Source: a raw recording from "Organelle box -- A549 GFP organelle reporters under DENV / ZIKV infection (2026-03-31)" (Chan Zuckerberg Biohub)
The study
Live A549 human lung adenocarcinoma cells, each well carrying one GFP-tagged organelle marker, were imaged in 3D every 6 h on a spinning-disk confocal, either uninfected (two wells) or infected with Dengue or Zika virus. The collection allows organelles and cell shape to be compared between these conditions.

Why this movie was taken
It is one field of an uninfected control well (B3), one of 17 uninfected fields with this marker; nobody chose it for what it shows. Left panel, grey: GFP-tagged EEA1, a marker for early endosomes, as a maximum projection that may not span the cells' whole depth, shown reduced in size, with gamma 0.7 and fixed contrast; the brightest parts can saturate. Right panel: label-free phase of the same field, one plane, reconstructed from brightfield. Scale 0.352 µm per pixel. Only 4 frames, at 0, 6, 12 and 18 h after the first frame, so cells can move, divide or detach unseen between frames. Bleaching, drift and focus were not corrected. There is no nuclear or infection channel, and no virus was added to this well. Fields of one well may overlap and are not independent replicates.

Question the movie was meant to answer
Without infection, how do the EEA1 signal and the number, shape and arrangement of the cells compare from frame to frame over 18 h, if they differ at all?

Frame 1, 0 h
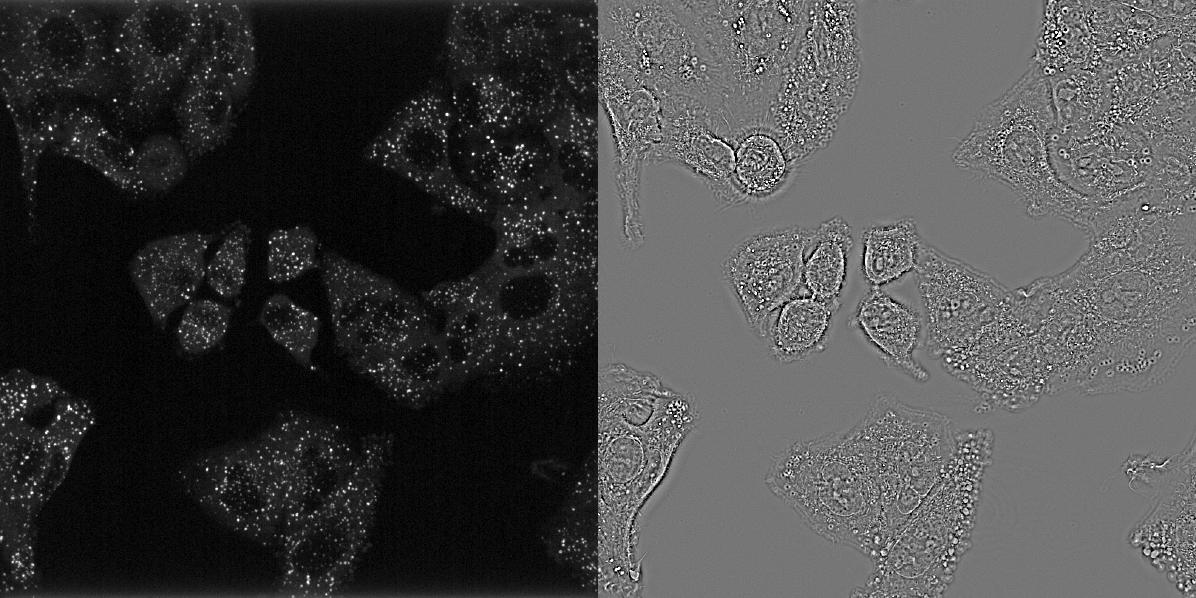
These A549 cells are sorting what they take up from their surface: endocytic vesicles fuse into early endosomes, from which cargo is recycled or sent on toward lysosomes. In work on other cells, EEA1 is recruited from the cytosol by Rab5 and the lipid PI3P, and its long coiled coil tethers endosomes before they fuse. GFP-EEA1 should therefore report both a membrane-bound pool, seen here as puncta, and a cytosolic pool, seen as the haze between them. With no virus added, the field sets the baseline for how endosomes and cell arrangement vary through growth and movement alone.

At the start the culture is subconfluent, with spread cells joined in islands, bare substrate between them, and five small, compact cells clustered near the centre. Puncta are scattered through the cytoplasm and largely spare the dark ovals, most of which are probably nuclei. Their density and brightness differ between neighbours, perhaps through unequal expression or cell thickness. One rounded cell at the edge of the upper-left island has a diffuse EEA1 signal with few distinct puncta; it may be entering or in mitosis, but weak attachment or a projection missing part of its height could look similar. The small central cells could be recent progeny or simply poorly spread; one frame cannot tell.

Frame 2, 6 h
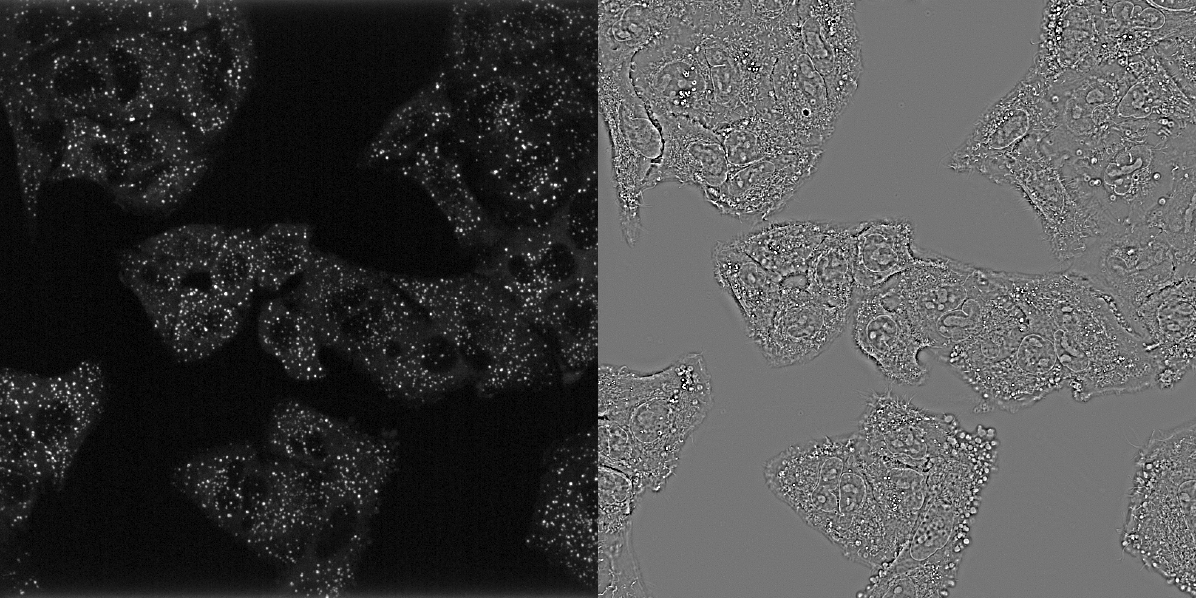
The cells are spreading and making contact, turning separate small cells into continuous islands while early endosomes stay dispersed. The five small central cells have flattened and closed most of the gaps between them: the left three now form one patch around a small opening, and the other two, one of which already abutted the large island on the right, link it to that island. This probably reflects lamellipodial spreading followed by cell–cell adhesion, which suits either recent progeny or late-attaching cells.

Where the rounded cell sat, two flat cells now lie with their nuclei facing each other across a shared border, so it probably divided, although neither mitosis nor cleavage was seen and a neighbour could have moved in. Bright EEA1 puncta are about four times as dense there as in the rounded cell. In other human cells clathrin-mediated uptake stops in early mitosis and resumes in late anaphase [PMC3924242], which would fit dim endosomes refilling afterwards; rounding out of the imaged depth is the alternative. In the lower island's left cell, one nuclear outline has become two pressed together, either a second division or a binucleate cell.

At the lower right, a cell occupies more of the field, having spread or moved in. Puncta still vary between neighbours and show no field-wide clustering or loss. Round, bleb-like bodies, already present at 0 h on the lower island's right edge and on the lower-right cell, persist on both; the lower island remains attached and rich in puncta, so they alone do not indicate death.

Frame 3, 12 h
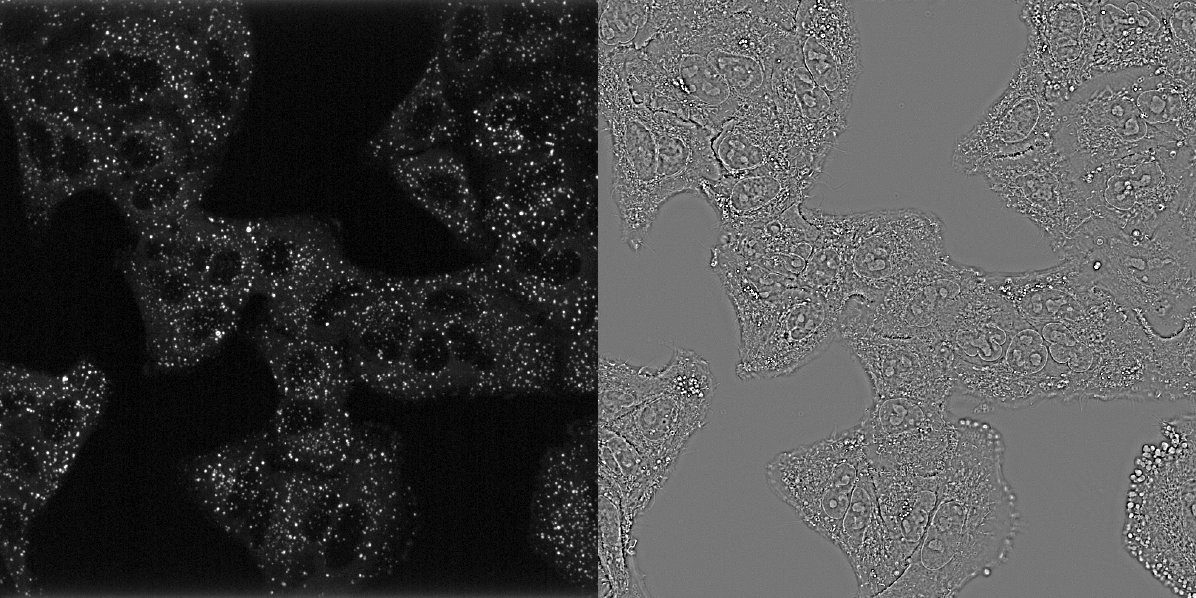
The islands are merging into one connected sheet as cells at their edges spread and migrate across bare substrate. The central patch now touches the upper-left island, and its small opening has closed. Below it, a central cell and the top of the lower island have extended toward each other, forming a bridge about one cell wide. Actin-driven protrusion followed by cadherin adhesion probably underlies this; division could add cells, but none is caught here.

The lower island's right edge has lost most of its round bodies and spread by roughly 10 µm into a broad, thin lamella, further evidence against death there. EEA1 puncta are sparser and dimmer toward its margin, as is the cytosolic haze, so the thin cytoplasm probably holds less of everything. The lower-right cell keeps and even crowds the bodies it already carried, so each cell's edge behaves separately. Blebs are the likeliest identity, since the bodies contain faint GFP haze like cytoplasm, but retraction remnants remain possible.

Early endosomes remain abundant and dispersed through the rearrangement. A few puncta are enlarged to about 2 µm, and one in the left central patch looks ring-like, as expected of EEA1 on the membrane around a lumen, perhaps after endosome fusion; so few do not indicate a general shift.

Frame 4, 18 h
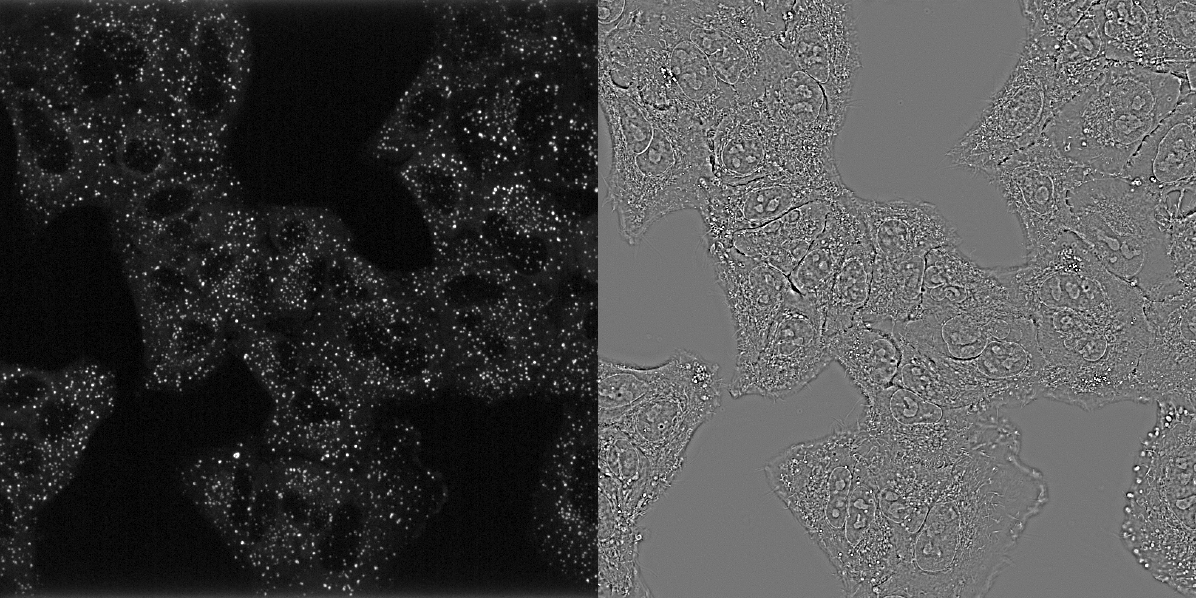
The joined sheet is now packing as well as spreading. In the centre, several narrow cells with sharper borders stand side by side where cells were broader at 12 h, and about four nuclei there have become about seven, including two facing each other across a border just above the bridge where one lay before. Division during the six hours is the likeliest reason, though inward crowding could contribute and no mitosis is caught. Lobed and paired nuclei within single cells keep this from being a cell count.

The upper gap is narrowing from both sides: the right island has advanced by several micrometres, and the central cells and upper-left island have filled the notch between them by up to about 17 µm. The lower island's thin lamella has advanced a further 8–14 µm along much of its length and ends in a ruffled margin, probably sustained by actin polymerisation. In its outer 9 µm or so EEA1 puncta are about half as dense as in the cell body; endosomes mostly stay where the cell is thicker. The lower-right cell still carries edge bodies, yet has reached toward the right island and may touch it.

Early endosomes remain discrete and dispersed, and cell-to-cell differences persist. The 12 h ring is no longer evident, but a similar enlarged punctum sits in the lower island, so such endosomes are occasional and probably transient. Over 18 h, then, cell arrangement changes far more than EEA1 distribution: cells cover about 70% of the field against 55% at the start, while puncta per cell area stay nearly constant.

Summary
A549 cells join into epithelial islands by spreading, crawling and adhering, while endocytosis continues to feed their early endosomes. In other work, Rab5 and PI3P recruit EEA1 [PMC12162657], which tethers vesicles before fusion; here GFP-EEA1 puncta report that membrane-bound pool and the haze probably its cytosolic pool.

At 0 h the islands are separate, five compact cells lie between them, and one rounded cell has mostly diffuse EEA1. By 6 h the compact cells have flattened and linked to the right island, and two flat cells with facing nuclei and bright puncta occupy the rounded cell's place, probably its daughters. By 12 h the central patch has joined the upper-left island and a narrow cell bridge reaches the lower island. By 18 h the centre holds narrower, closely apposed cells with more nuclei, and the lower island's lamella extends further. Actin-driven protrusion and cadherin adhesion probably drive the joining, and division probably contributes, though no mitosis was caught in progress. Early endosomes stay discrete and dispersed throughout.

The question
The movie answers this partly. Arrangement changes clearly: separate islands and compact cells at 0 h become linked at 6 h, bridged at 12 h and more tightly packed at 18 h, as cell cover rises from about 55% to 60, 66 and 70% of the field. Three other uninfected fields fill in the same way. Shape changes too, from compact to flat by 6 h, then narrower in the centre by 18 h. Cell number probably rises: the rounded cell is replaced by two, and about four central nuclei at 12 h become about seven at 18 h. Movement between cells, entry into the field, lobed or paired nuclei and missing nuclear labelling prevent a reliable count. EEA1 remains punctate, dispersed and variable between neighbours, at 8.1, 8.1, 8.3 and 8.5 detected puncta per 100 µm² of cell area, with no evident field-wide clustering or loss. Cytosolic haze varies by less than 10%, too little to separate from bleaching, focus or projection depth. These fields cannot represent all uninfected cells.

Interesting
1. The lower island's broad lamella holds fewer and dimmer EEA1 puncta than the cell body at 12 and 18 h, about half the density in its outer 9 µm at 18 h. The outer 4 µm of other margins is sparse too, and haze also falls in the lamella. Thin leading edges may simply contain less cytoplasm, exclude early endosomes, or hold ones too small to detect. I am fairly sure of the pattern, unsure of its cause. Fast 3D imaging with a membrane marker, a cytosolic volume marker and endogenous EEA1 staining would test it.

2. Round edge bodies line both the lower island and the lower-right cell at 0 and 6 h. The lower island has mostly lost them by 12 h as it spreads, while the lower-right cell keeps them to 18 h. Faint GFP inside favours cytoplasm-filled blebs over empty retraction remnants; loss without death is clear on the lower island, identity is not. Minute-scale imaging with actin and annexin V markers, with and without myosin inhibition, would separate these.

3. Some island corners, such as the right island's left tip and the lower island's left tip, stay within about 3 µm over 18 h while the lower island's right margin advances by about 20 µm. Stable adhesions may anchor them, though retraction and return between frames is possible; I am moderately sure. Paxillin imaging and traction-force microscopy could test this.

